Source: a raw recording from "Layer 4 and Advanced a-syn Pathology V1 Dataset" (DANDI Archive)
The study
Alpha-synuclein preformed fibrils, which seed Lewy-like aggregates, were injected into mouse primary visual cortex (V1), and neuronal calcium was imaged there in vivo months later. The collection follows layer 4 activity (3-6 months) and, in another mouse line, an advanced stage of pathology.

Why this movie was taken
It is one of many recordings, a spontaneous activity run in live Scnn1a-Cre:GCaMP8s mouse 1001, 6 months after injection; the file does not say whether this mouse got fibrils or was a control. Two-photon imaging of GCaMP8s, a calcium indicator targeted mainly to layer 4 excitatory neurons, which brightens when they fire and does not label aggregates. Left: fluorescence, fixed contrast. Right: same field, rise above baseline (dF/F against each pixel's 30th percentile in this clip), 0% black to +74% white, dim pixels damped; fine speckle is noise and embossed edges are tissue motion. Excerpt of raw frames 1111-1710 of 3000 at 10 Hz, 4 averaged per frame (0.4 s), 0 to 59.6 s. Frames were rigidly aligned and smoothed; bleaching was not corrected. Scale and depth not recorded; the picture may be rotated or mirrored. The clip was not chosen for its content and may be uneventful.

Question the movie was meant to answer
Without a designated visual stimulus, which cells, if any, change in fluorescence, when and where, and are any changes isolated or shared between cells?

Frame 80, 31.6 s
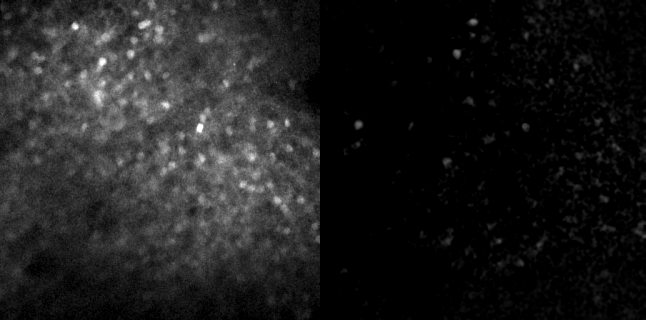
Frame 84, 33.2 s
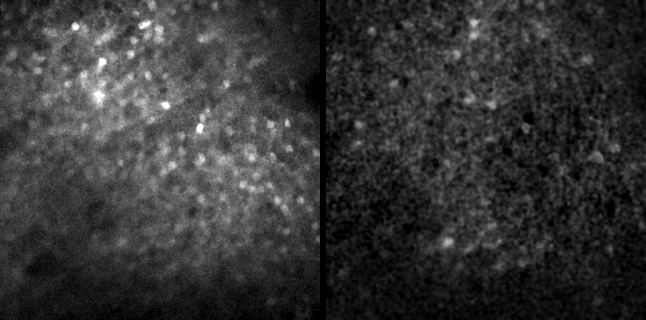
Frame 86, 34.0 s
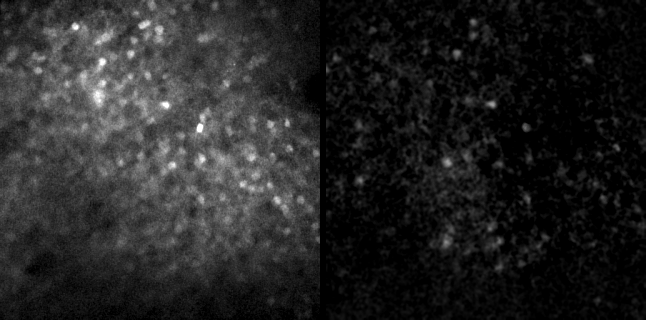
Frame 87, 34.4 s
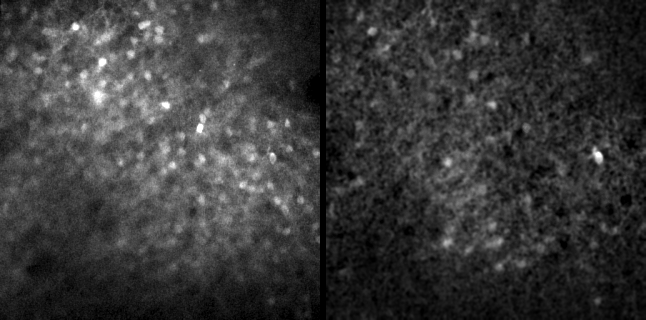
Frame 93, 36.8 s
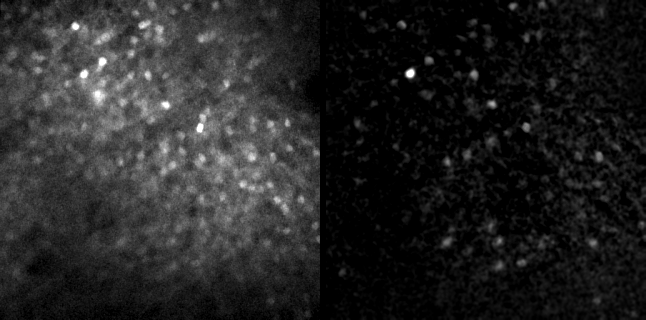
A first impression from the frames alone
The same three layer 4 somata appear to be recruited together twice, about 8-10 s apart. At 28.8-32.0 s two stacked flank somata and a more distant band-edge soma rise together and fade together. The same three positions are raised again at 38.8-39.6 s and decline together to 40.8 s, with only weaker signal between. The notes treat these as separate events and do not link the identities. Repeated co-activation without a stimulus is what a recurring spontaneous ensemble would look like, and in other work spontaneous V1 activity can replay such groups. That these are the same cells rests on matching positions by eye, and the grouping was chosen after seeing it, so chance among about seventy active cells is a real alternative.

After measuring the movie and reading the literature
Three neurons share one long bumpy active spell
Three neurons in a mouse's visual cortex brightened in the same 20 seconds and peaked together about eight seconds apart, but they began at different times and stayed raised in between, and hundreds of other groups of three in the same field were at least as closely linked.

The test that would settle the claim, recurrence of this trio over the full run with behaviour recorded, could not be run. What follows rests on one 60 s excerpt.

The three neurons are real, and they are the same three in both windows. Two sit 20 px apart (A, B); the third (C) lies over 90 px away. Registration is good to half a pixel and the rises survive every neuropil correction tried. They are the three strongest of 8 somata, of 198, raised in both windows. So the first reader saw something true.

The timing needs correcting. In the first episode A and B step up at 26.8 s and C two seconds later, with a smaller shared bump at 30.4 s. The second rise, at 38.0-38.4 s, is close to joint. Between the two, A, B and C keep 54, 72 and 79% of their smaller peak. This is one long active spell with bumps, not two separate recruitments. The second bump is also shared by many cells: 37-38 somata are raised, against 12-16 in the first window.

Is the trio a special group? Its correlations are high (97th to 99.6th percentile), and with slow change removed all three pairs still exceed time-shifted data, so the reader's own refutation is not met. But 1,099 trios are at least as tight and 636 of them also share two or more step times, involving 106 of 198 somata; shifted data give 83 and 29. The field is full of such groups, and this one was picked after viewing. Nor do the two bumps draw on the same cells across the field: 13 step at both times, 11.3 expected. A broader set following the trio is not shown either (14 cells, 10.3 by chance, p=0.15), and I withdraw that part of my first account.

The most distinctive part is the neighbouring pair. A-B coupling exceeds every other of 469 distance-matched pairs and persists weakly outside the spell (0.28), while C's links almost vanish there (0.09, 0.07). One cell seen twice is unlikely but not excluded.

No other opened recording shows this field (0 of 4; a check, control matched). An excess of trios with shared steps appears in 3 of 3 other spontaneous movies.

Spontaneous visual cortex ensembles are known in layer 2/3 (PMC8376248), and spontaneous movements engage many visual cortex cells including layer 4 (PMC9512619). Cause is untested here. Injection status is not stored, so nothing is attributed to pathology. Verdict: real calcium rises in three cells, most likely ordinary correlated activity; a small A-B assembly remains possible.

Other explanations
1. A true small assembly, most plausibly a pair A-B with C loosely attached: about 25%. For: with slow change, field signal and population mean removed, A-B r=0.53, above every other of 469 distance-matched pairs, and still 0.28 outside the spell; shared steps at 26.8, 30.4 and 38.4 s. Against: AC and BC rank only at the 92nd and 96th percentile for their distance and fall to 0.09 and 0.07 outside the spell; C is 2 s late in episode 1; picked after viewing.

2. Chance overlap of long transients: about 8%. For: shifted data still give 29 trios as tight with two shared steps; only 13 against 11.3 cells step at both times. Against: fast correlations of all three pairs exceed shifts.

3. Field brightness, motion or neuropil: about 2% for the main rises, possibly more for the small 30.4 s bump. For: most tissue regions scale with the field (slopes 0.73-1.07, dark vessel 0.19), and both joint peaks coincide with field maxima. Against: rises survive the soma/ring ratio; correlations with field 0.07-0.30, motion 0.24 or less.

4. A and B as parts of one cell or optical spill: unlikely, not excluded; the high A-B coupling would fit it. Two separate spots 20 px apart, and B/A size changes from about 0.57 to 0.79 between episodes.

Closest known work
Nearest, PMC8376248 (passages opened), Long-term stability of cortical ensembles: spontaneous ensembles in mouse visual cortex layer 2/3, detected with circular-shift surrogates, many stable for weeks. Same: spontaneous coactive V1 groups by two-photon imaging. Differs: layer 2/3, long repeated recordings, formal detection. What is left as new here: only one anecdotal case in a layer 4-targeted line, in a 60 s clip.

PMC9512619 (passages opened): spontaneous fidgets coincide with activity in up to 47% of excitatory visual cortex neurons, Scnn1a and layer 4 included. Differs: behaviour was filmed.

PMC8643497 (passages opened): striatal fibrils raise spontaneous activity and whisking-linked correlations in S1 layer 2/3, with no change in stationary epochs. Differs: area, layer, injection site, known controls.

PMC9197391 and PMC4338011 (not opened; listings only): ensembles in visual cortex; anaesthesia and spontaneous correlations.

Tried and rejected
Excluded as cause of the main rises: saturation, motion, neuropil coefficient, field brightness.

Processing: traces were rebuilt from the fluorescence panel, so the dF/F display and its 30th-percentile baseline did not create them. Averaging four frames hides order within 0.4 s and can make near-synchronous steps look simultaneous; it cannot make the 2 s lag. The single plane cannot rule out out-of-focus light. A 60 s excerpt makes a long shared spell look like an ensemble and weakens time-shift tests.

Discounted: the single-trio shift test (p near 0), because the trio was picked afterwards; the window-pair count in a check (5 co-raised against 10.7 in shifted data), because shifting moves other activity in; a combined-feature count in a check (0 trios), because rounding the threshold to 0.66 excluded the trio itself, repeated correctly in a check.

Withdrawn from the first submission: that 17 ROIs form a broader co-elevated set (14 besides the trio, p=0.15).

